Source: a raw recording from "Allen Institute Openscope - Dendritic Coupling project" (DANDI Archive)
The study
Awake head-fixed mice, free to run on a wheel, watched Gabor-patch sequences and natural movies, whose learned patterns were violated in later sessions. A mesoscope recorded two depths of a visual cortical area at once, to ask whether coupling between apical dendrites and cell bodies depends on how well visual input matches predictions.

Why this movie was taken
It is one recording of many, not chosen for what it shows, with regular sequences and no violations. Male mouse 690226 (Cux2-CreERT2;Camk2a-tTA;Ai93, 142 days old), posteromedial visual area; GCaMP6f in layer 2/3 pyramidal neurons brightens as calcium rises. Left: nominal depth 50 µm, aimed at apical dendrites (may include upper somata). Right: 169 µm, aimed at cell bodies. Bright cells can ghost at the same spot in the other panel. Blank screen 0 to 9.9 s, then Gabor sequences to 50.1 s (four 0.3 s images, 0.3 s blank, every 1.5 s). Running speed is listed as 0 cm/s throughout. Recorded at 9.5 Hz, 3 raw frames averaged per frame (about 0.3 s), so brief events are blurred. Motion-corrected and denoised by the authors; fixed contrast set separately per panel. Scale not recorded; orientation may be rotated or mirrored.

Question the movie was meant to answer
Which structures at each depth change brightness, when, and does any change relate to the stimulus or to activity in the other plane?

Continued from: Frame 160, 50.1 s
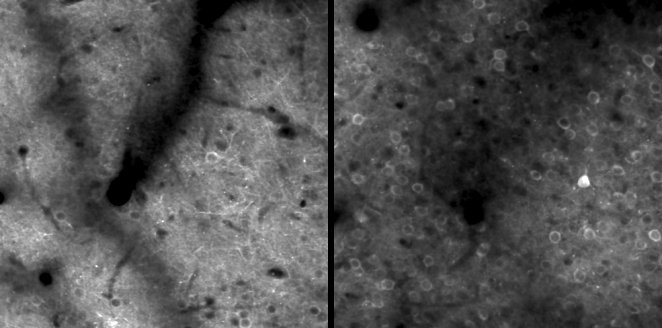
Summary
Layer 2/3 pyramidal neurons combine input near the soma with input on superficial tufts. Dendritic spikes and back-propagating action potentials both load branches with calcium, which GCaMP6f reports without separating the sources. On the blank screen, an arbor beside a shallow ringed soma was bright at 0.0 s and fired again at 2.2 and 6.9 s, a neuron apparently sampled at both depths fired at 3.8 s, and a filled deep soma burst until about 8.5 s. When Gabors began at 9.9 s, the neuropil rose at both depths together, by about 6% in the shallow plane and 4% in the deep one. It rose again after many later sequences, by very unequal amounts. Resolved cells took turns on top of this. The candidate cross-depth neuron fired four times from 12.9 to 17.6 s, then at 34.7 and 47.0 s. The arbor fired near 20.5, 26.5, 29.6, 31.0, 32.5 and 38.4 s. From about 41 s large dendritic events became sparse, while the neuropil still responded to some sequences.

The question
Largely yes. Whole arbors, short dendrites, puncta and neuropil change at the shallow depth; single somata, neurites and neuropil change at the deeper one. Some changes relate to the stimulus. On average the neuropil starts to rise at sequence onset, peaks about 0.6 to 0.9 s later and falls during the blank, a rhythm strongest at the 1.5 s sequence period and absent from a natural-movie recording of the same mouse. The arbor's six strong events during the Gabors all rise within about 0.1 s of a sequence onset, though most of the 27 onsets evoke none. A deep soma near the upper vessel, silent on the blank screen, fires about 0.9 to 1.25 s after onset on at least nine sequences, as a response to the fourth image would. The candidate neuron's timing was inconsistent.

Between planes, three links stand out: the shared neuropil response; the candidate neuron, whose shallow branches, deep neurites and soma-sized glow rose together on the blank screen and during Gabors; and dendrites across the large vessel, which repeatedly rose with deep neurites (20.5, 26.5, 31.0, 40.0 s). One parent or co-driven neighbours could explain the last two, with some ghosting. The arbor had no consistent deep soma, which does not prove decoupling, because its parent may lie outside the slice.

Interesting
First, the arbor recruited the same separated branches in each strong event (compare 0.0 and 32.8 s), with almost identical time courses, while a weak event at 16.7 s barely reached its distant segments. In layer 5 neurons of primary visual cortex, tuft events are likewise mostly widespread, and branch-specific ones are rare and small [PMC6974354]. I am fairly sure of the pattern, not of its cause. Faster imaging with somatic recording or voltage imaging could separate back-propagating from dendritic spikes.

Second, stimulus-locked cells skipped many sequences. In an earlier study with similar sequences, Gabor positions were fixed for each image but the mean orientation changed from sequence to sequence [PMC10860604]; if that holds here, orientation tuning could produce the skipping, as could adaptation or arousal. The arbor's early timing might also reflect anticipation. Sorting responses by orientation and omitting the first image would test these.

Third, thin neurites lost signal before larger compartments: the filled soma outlasted its neurites after 8.5 s, a branch point outlasted its twigs at 11.0 s, and the deep glow outlasted its neurites at 18.0 s. Surface-to-volume clearance is likely, though continued somatic spiking or indicator saturation could contribute. Fitting decays after isolated evoked spikes, across branch diameters, would tell. This matters because unequal decay could mimic decoupling.

